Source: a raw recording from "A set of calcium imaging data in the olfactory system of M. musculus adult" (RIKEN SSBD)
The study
Two-photon GCaMP imaging in living adult mice at several levels of the olfactory system (sensory neurons, their axon terminals, mitral/tufted cells), comparing activity during nasal airflow with activity during odors at several dilutions.

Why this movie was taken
It is one trial of a concentration series that also includes other guaiacol dilutions, acetophenone and a no-odor blank. The mouse is tracheotomized, with artificial sniffing, one cycle per 0.6 s (inferred). GCaMP3 reports calcium in olfactory bulb mitral/tufted cells, inferred to be their dendrites in glomeruli. Odor: guaiacol 1:100 (from the file label). Stimulus times are not recorded; onset at about 55 s is inferred from sampled trials of the series, and odor end is unknown. Both panels show the same 453 x 24 µm strip, 0.66 µm per pixel, enlarged 3x. Top: fluorescence (gray, gamma 0.8, lightly smoothed). Bottom: dF/F against the mean of 48-53 s: black no change, red +30%, yellow +80%, white +150% or more, blue -25%, cyan -50%; 4 µm blur, detector offset not subtracted. 214 frames, 0.103 s apart, each the mean of 3 scans, covering 48.0-69.9 s of a 73 s recording. No motion or bleaching correction. Individual glomeruli are not labelled.

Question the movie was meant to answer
Does mitral/tufted calcium signal change during this odor trial, and if so where, when and in which direction?

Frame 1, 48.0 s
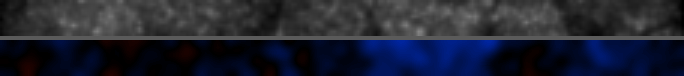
Mitral and tufted cells, the output neurons of the olfactory bulb, are at rest or nearly so before the inferred odor onset. The strip probably crosses several glomeruli, where each cell's apical dendritic tuft receives glutamate from the axons of sensory neurons that share one receptor type. Patches of GCaMP3-bearing neuropil separated by dimmer gaps fit dendritic tufts with borders between them, although a gap could also be a vessel or weakly expressing tissue.

In other work, sensory input excites these dendrites both directly and through external tufted cells, while periglomerular and short-axon cells inhibit them, so calcium can rise or fall with odor. Sensory neurons also respond to airflow pressure, so artificial sniffing alone can drive the circuit. Guaiacol at 1:100, fairly concentrated in this series, will test which glomeruli add to, or subtract from, that airflow-driven activity.

Calcium is not uniform even now: one stretch of roughly 85 µm, about the width of a glomerulus, sits modestly below its own 48–53 s average, while most neighbours lie near theirs. Its dendrites must therefore be brighter at other moments of the baseline, probably through sniff-linked or spontaneous activity, though slight tissue movement could contribute. A single frame cannot show a rhythm, and this dip is not odor inhibition.

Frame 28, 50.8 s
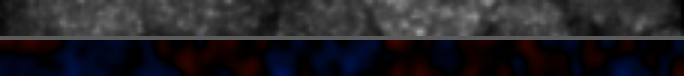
Mitral and tufted dendrites pulse with the artificial sniff before any odor, and they do so in glomerulus-sized units. The roughly 85 µm stretch that started low peaks 6–13% above its mean at about 48.2, 48.8, 49.4, 50.1 and 50.6 s and sinks about 10% below it in between: one pulse per 0.6 s sniff. Its narrower neighbour, across a dim gap, pulses about 0.1 s later and more irregularly.

A tuft-like patch beyond the widest dim gap swings by only about 5% and crests at 49.0, 49.6 and 50.2 s, roughly 0.2 s after the 85 µm stretch. The animal breathes through its trachea, so a rhythm locked to the nasal pump points to airflow-driven input; in other work sensory neurons respond to mechanical stimuli and sniff-induced oscillations of output neurons are glomerulus-specific (PMC12506969).

Phase is uniform within a tuft and changes abruptly at its border, while the tissue shifts sideways by less than 0.1 µm with each sniff. Movement therefore explains little, although a small focus change is not excluded. These swings are the background an odor response must exceed or outlast.

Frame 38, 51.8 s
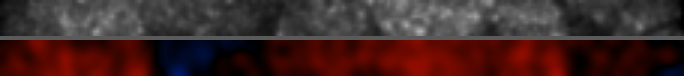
Mitral and tufted dendrites are still at baseline, following the sniff, but one pulse now comes out larger across several glomeruli. The brightest tuft-like patch crests at 51.2 s, about 9% above its mean, bottoms at 51.6 s and reaches about 14% at 51.8 s, one sniff later. At 51.8 s the outermost patch, which usually swings by only about 3%, is up 11%, and the brightest patch's small neighbour is up 14% and still rising.

The patch beside the widest dim gap differs: it crests at 51.4–51.5 s and is at or just below its mean at 51.8 s, keeping its own later phase.

The larger pulse probably reflects a stronger sniff or a spontaneous burst reaching several tufts. Fine dendritic spots keep their places at crests and troughs, and the image does not jump at 51.8 s, so sideways movement does not explain it; a brief focus change remains possible. One large pulse is not an odor response.

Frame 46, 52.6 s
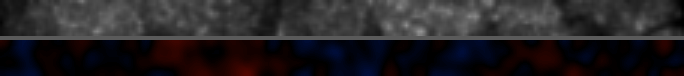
Mitral and tufted dendrites remain at baseline, and the large pulse of 51.8 s is over within one sniff. The brightest patch falls from about 14% above its mean to about 10% below it by 52.1–52.2 s, then crests near 12% at 52.4 s, back in its usual range. Its smaller neighbour peaks at about 20% at 51.9 s, filling its territory up to the bordering gaps, is near its mean by 52.2 s and reaches only about 6% on the next sniff.

The patch beside the widest dim gap is high at 52.0–52.1 s, low at 52.3 s and slightly high again at 52.6 s, so it repeats with the sniff about 0.2 s after the brightest patch. Such containment and stable phase favour shared glomerular input, probably airflow-driven sensory release arriving at different delays.

The next pulses are no larger than earlier ones, so nothing is building toward a sustained response.

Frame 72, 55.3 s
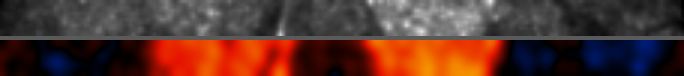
Two glomeruli switch on abruptly at 55.2–55.3 s, and guaiacol is probably only part of the cause. Through 55.1 s the mitral and tufted dendrites only pulse with the sniff. The patch beside the widest dim gap starts first, reaching about 23% at 55.2 s and 36% at 55.3 s; the brightest patch follows within about 0.1 s, reaching nearly 50%. A thin process along the gap brightens too, to about 30%.

The patch between them stays near its mean, and the rises end sharply at neuropil borders while fine texture holds its place, so movement or focus cannot easily explain this. The no-odor blank separates the two. There the brightest patch also rises, to about 45–50%, within 0.2 s of this time, so its onset may include airflow or pressure from valve switching, or residual odor. The patch beside the gap shows no such rise in the blank but responds in both weaker guaiacol trials, so its sensory neurons probably detect guaiacol.

The outer patches' slight dips match baseline swings, so inhibition is not shown.

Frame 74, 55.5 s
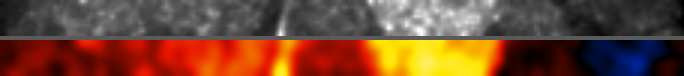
Excitation is deepening unevenly across glomeruli. The dendrites in the brightest tuft climb from nearly 50% to about 80% above their mean, mostly by 55.4 s and then more slowly, while the other early responder stays at about 35%. Part of that difference is not guaiacol's doing: in the blank the brightest tuft alone rises, to about 45% by 55.5 s. What guaiacol adds is therefore smaller than the full height, and may depend on receptor binding, or on how strongly local inhibition limits each glomerulus. The thin process along the widest dim gap rises to at least 60%; it is probably a dendrite of an activated tuft, though not necessarily one seen here.

Activity is also less confined than at 55.3 s: the tuft between the responders reaches about 20%, and the outer neuropil beyond the weaker responder about 15%, patchily. These could be later, weaker recruitment, and neither tuft rises this way in the blank; scattered light could add to the middle one.

The patch at the opposite end stays about 5–10% low, arguing against uniform brightening but still too small to show inhibition.

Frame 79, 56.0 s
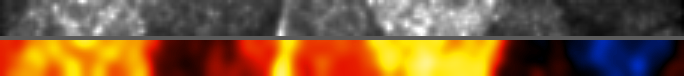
Guaiacol's excitation now splits by timing. Dendrites in the outer tuft beyond the weaker responder hold near 15–25% until 55.8 s, then climb to about 40–70% by 56.0 s. Their sharp border and stable texture fit one glomerulus being recruited late, so this rise is stronger than the "weaker recruitment" suggested earlier. It comes about 0.6 s after the first responses, so a second odor-laden inhalation may drive it, though slow receptor activation is also possible.

The weaker responder meanwhile falls to about 5–10% over most of its width, mainly after 55.8 s. Its opposite sniff phase, already seen at baseline, or lateral inhibition from the rising neighbour could explain this; the fall is fast for GCaMP3, so a focus contribution remains possible.

The brightest tuft stays near 80–90%, suggesting sustained drive, and the middle tuft reaches about 30%. The thin process stays high, so it probably does not belong to the falling tuft. The opposite end remains roughly 10–15% low: persistent, but only a candidate for inhibition.

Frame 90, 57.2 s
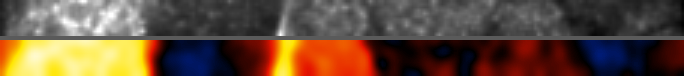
Two glomeruli now go opposite ways. The brightest tuft's mitral and tufted dendrites slip only slightly until 56.4 s, then fall from about 75% to 45% by 56.6 s, 15–20% by 56.9 s and near baseline at 57.2 s, while their fine texture stays in place. The earlier "sustained drive" was wrong: this response is transient. In the same tuft guaiacol at 1:900 or 1:2700 brings no such collapse, so it probably depends on concentration. In other work nearly half of mitral/tufted glomeruli respond less as concentration rises beyond an optimum, explained there by rising inhibition (PMC11908152); receptor adaptation is an alternative.

The outer tuft meanwhile climbs in sniff-spaced pulses, cresting near 73% at 56.1 s, 97% at 56.6 s and 110% and rising at 57.2 s, with falls to 55–65% between. Successive odor-laden sniffs are probably adding calcium, so odor removal does not easily explain the collapse.

The middle tuft and thin process stay elevated. The half of the former weaker responder next to the outer tuft sinks about 6% below baseline, possibly through lateral inhibition. The opposite end has averaged about 10% low for three sniffs, with its pulses roughly halved; the blank shows at most 3%, so inhibition there is now supported.

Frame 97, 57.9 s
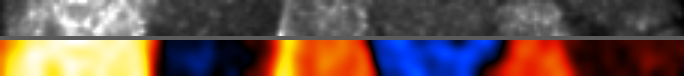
Mitral and tufted dendrites in the brightest tuft go from a finished excitation into suppression. Their calcium falls from near baseline at 57.2 s to 12% below by 57.5 s and about 20% below by 57.8–57.9 s, smoothly, without a pulse when their neighbours next follow the sniff. Clearance after excitation would stop at baseline, so these dendrites have probably lost their airflow-driven or spontaneous activity too. In the blank the same tuft keeps pulsing by about 12% and stays, on average, above baseline at this time, so the loss belongs to the odor trial. Periglomerular or short-axon inhibition could do this, though sensory adaptation or the cells' own after-hyperpolarization could contribute. Fine spots dim in place, and the stop at tuft borders argues against bleaching or movement.

Other glomeruli are still driven. The outer tuft crests near 120% at 57.3 s, falls to about 80% at 57.6 s and reaches 124% by 57.9 s. The smaller tuft beside the suppressed one crests near 27% at 57.4 s and 36% at 57.9 s, a late recruit. That 0.6 s spacing matches the sniff.

At the opposite end the pulses grow again, from a crest at baseline at 57.3 s to about 7% above at 57.9 s, so its early inhibition is lifting.

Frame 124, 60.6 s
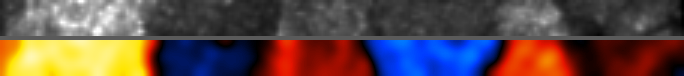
Most tufts now separate into sniff-driven excitation and near-silence. The outer tuft's mitral and tufted dendrites pulse with every sniff between about 85% and 130% above baseline. The small tuft is recruited further with each sniff, cresting at 52%, 63%, 66% and 71% between 58.5 and 60.3 s and falling to 30–45% between. The opposite end follows: its crests grow from 14% at 58.4 s to about 28% at 60.2 s, with falls to near baseline, so the earlier dip there has turned into pulsed excitation. In the blank neither tuft does this. Building input or lifting inhibition could explain it.

The formerly brightest tuft stays about 25% below baseline and has lost its rhythm, from swings of about 11% to under 1%. The former weaker responder is also quiet, 5–9% low with swings of about 1% instead of 5%. Persistent inhibition or loss of sensory drive fits both better than a brief after-hyperpolarization.

The middle tuft fades from about 45% to 20%, and the thin process from roughly 70% to 30%. They pulse nearly half a sniff apart, and acetophenone raises the process while the middle tuft stays near baseline, so the process probably belongs to another glomerulus. The middle tuft also crests about 0.25 s later in the sniff than before odor.

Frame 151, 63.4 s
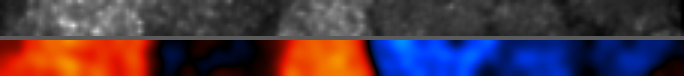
The whole pattern reorganizes at about 61.2–62.0 s, most likely because the odor ends. The outer and middle tufts also change abruptly between 61.2 and 61.6 s in the two weaker guaiacol trials and the acetophenone trial, which fits a shared valve time better than chance interactions between glomeruli.

The small tuft's mitral and tufted dendrites give their largest pulse, 74%, at 61.0 s, then fall to about 20% at 61.6 s, baseline by 61.9 s and 15–18% below from 62.5 s. The opposite end crests at 33% at 60.9 s and only 15% at 61.4 s, then lies mostly 6–15% low. The outer tuft's crests drop from 123% to 92% and then 45%, ending near 40%.

The middle tuft instead rebounds from about 20% to 54% at 61.6 s and then pulses between about 30% and 55% with each sniff, an off-response. Release from odor-driven inhibition, or odor clearing to a more effective concentration, could cause it. The thin process does not join: it keeps declining to about 20%, further evidence that it is separate.

The long-suppressed tuft stays about 26% low, so removing odor, if that is what happened, has not released it. The former weaker responder regains small sniff pulses from about 62.7 s.

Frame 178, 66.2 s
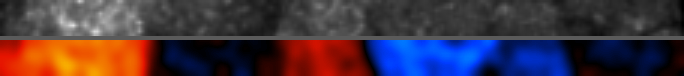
Mitral and tufted tufts now divide into those that still follow the sniff and those that appear silenced. The long-suppressed tuft stays 25–29% below baseline, now for about 8 s, and its small neighbour 14–20% low. Both are nearly flat, with sniff swings of about 1%, although before odor they swung by about 11% and 6%. In the blank both tufts keep pulsing, so they have probably lost sniff-driven activity, through lasting local inhibition or weaker sensory input.

The middle tuft pulses with every sniff, its crests sinking from 44% at 64.0 s to 34% at 65.3 s and standing at 39% at 65.9 s, with falls to 16–23% between, so its off-response is fading slowly. The outer tuft eases to about 35–40%, then climbs to nearly 60% at 65.8 s. If the odor ended near 61 s, this lasting calcium may reflect guaiacol clearing slowly from the nose: at 1:2700 the same tuft is back near baseline by about 66 s. The former weaker responder's pulses grow again, so its suppression was reversible.

The opposite end still pulses but its crests stay below baseline; its average is about 10% low, easing to 6% by 66 s, against 3–4% in the blank. It is therefore probably inhibited after the odor, and recovering.

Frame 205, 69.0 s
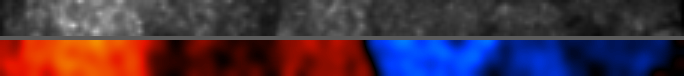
No general return to baseline has occurred about 8 s after the odor probably ended, but sniff-driven activity is being restored glomerulus by glomerulus. The opposite end again averages within about 3% of baseline and swings by about 7%, as before odor, so its low phase is over. The former weaker responder pulses from about 0% to 13%, at least its baseline strength. The outer tuft's mitral and tufted dendrites stay about 40–55% above baseline, through lingering guaiacol or an after-discharge.

The middle tuft pulses with every sniff between about 10% and 30%, its average sinking from 25% to under 20%. It now crests together with the former weaker responder, although before odor the two were about 0.4 of a sniff apart. The weaker responder and the opposite end have kept their phase, so the middle tuft is the one that moved, about 0.25 s later in the sniff. Odor can thus leave a changed timing as well as a changed amount of activity.

The long-suppressed tuft holds about 26% low, now for about 11 s, and its small neighbour about 15% low; both are almost without rhythm. Uniform bleaching cannot explain losses beside excited tufts; the blank drifts by up to about 7% over the trial, so a small part may be drift.

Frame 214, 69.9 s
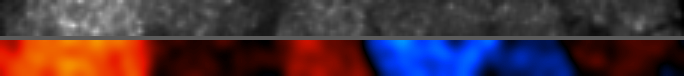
Mitral and tufted dendrites end the recording with an altered pattern, and the airflow rhythm survives only in some glomeruli. The opposite end swings from about 8% low at 69.0 and 69.6 s to 3–7% above baseline at 69.2–69.3 and 69.9 s, its normal sniff pulse. The former weaker responder and the middle tuft crest together at 69.4–69.5 s and dip together at 69.2 and 69.8 s, the middle tuft between about 7% and 20%.

The long-suppressed tuft (about 26% low) and its small neighbour (about 15% low) stay nearly flat. Loss of sniff-driven activity there is well supported, since both keep their rhythm in the blank; inhibition and weakened sensory input remain indistinguishable. The outer tuft is still 36–45% up.

Across this trial, glomeruli showed long-lasting excitation, transient excitation turning to suppression, slow recruitment that collapsed when the odor probably ended, an off-response with shifted sniff timing, or a temporary loss of rhythm. The blank reproduces only part of the brightest tuft's first rise and none of the other large changes, so guaiacol probably caused most of them, although stimulus times were not recorded.

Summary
Mitral and tufted cells carry the olfactory bulb's output. In each glomerulus, sensory axons excite their dendrites while local interneurons restrain them. Until 55.1 s every tuft pulsed with the 0.6 s artificial sniff, by about 3–11%, each at its own phase. At 55.2–55.3 s two territories switched on. The brightest tuft reached about 90%, collapsed after 56.4 s, was 20% below baseline by 57.9 s and then lay flat near 26% below. The other early responder faded by 56.0 s and temporarily lost its rhythm, while the outer tuft beyond it climbed in sniff pulses to 120–130%. The small tuft and, after an early dip, the opposite end were recruited sniff by sniff until 61.0 s, to 74% and 33%. Around 61.2–62.0 s, when the odor probably ended, both fell below baseline, the outer tuft dropped to about 40% and the middle tuft rebounded. At 69.9 s the outer tuft was still 45% up, the small tuft about 12% down and the brightest tuft 25% down. Odor drive and local inhibition probably shape these courses together.

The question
Yes: calcium changes in both directions, by glomerulus. Excitation begins at 55.2–55.3 s and exceeds baseline swings (compare 52.6 with 57.2 s). The outer tuft stays raised through 69.9 s; the middle tuft is raised throughout but more weakly. The brightest tuft rises, then stays suppressed from about 57.5 s; its small neighbour is excited from 57.4 to 61.5 s and suppressed after 62.0 s (63.4, 69.9 s). The opposite end is low at 55.6–57.2 s, excited in pulses at 58.4–61.5 s, low again until about 66 s, then back to its baseline rhythm. In the blank all tufts keep their rhythm and only the brightest one clearly rises, to about 50%, so its onset is partly not due to guaiacol; the later collapse and the other tufts' large responses probably are. Abrupt changes at 61.2–61.6 s in the other odor trials suggest a shared odor end near 61 s, but no stimulus times are recorded and each condition is a single trial. Drift in the blank is up to about 7% outside the brightest tuft, and the unsubtracted detector offset makes percentages approximate.

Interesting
1. The brightest tuft turned from excitation to suppression within about 1.5 s and lost its sniff rhythm for 12 s. At 1:900 and 1:2700 it stayed above baseline, on average, until about 61 s. In other work many mitral/tufted glomeruli respond less at high concentration, explained there by inhibition (PMC11908152). The switch is clear, the cause uncertain: inhibition, or failing sensory input. Imaging sensory terminals in the same glomerulus, then blocking GABA receptors locally, would separate these.

2. At 61.2–62.0 s recruited tufts collapsed while the middle tuft rebounded. An off-response to odor ending is likely, because the middle tuft jumps at the same time in the other odor trials; release from inhibition or odor washing out to a more effective concentration could cause it. Recording the valve, varying odor duration and measuring odor in the nose would test this.

3. The middle tuft came to crest about 0.25 s later in the sniff than before odor, and kept this timing to the end, while the opposite end kept its phase; in the blank nothing shifted. Odor thus probably changes when, not only how much, some output neurons fire. Sideways movement was under 0.1 µm per sniff, so it is an unlikely cause. Repeated trials, a measured airflow signal and a calcium-insensitive marker would test it.

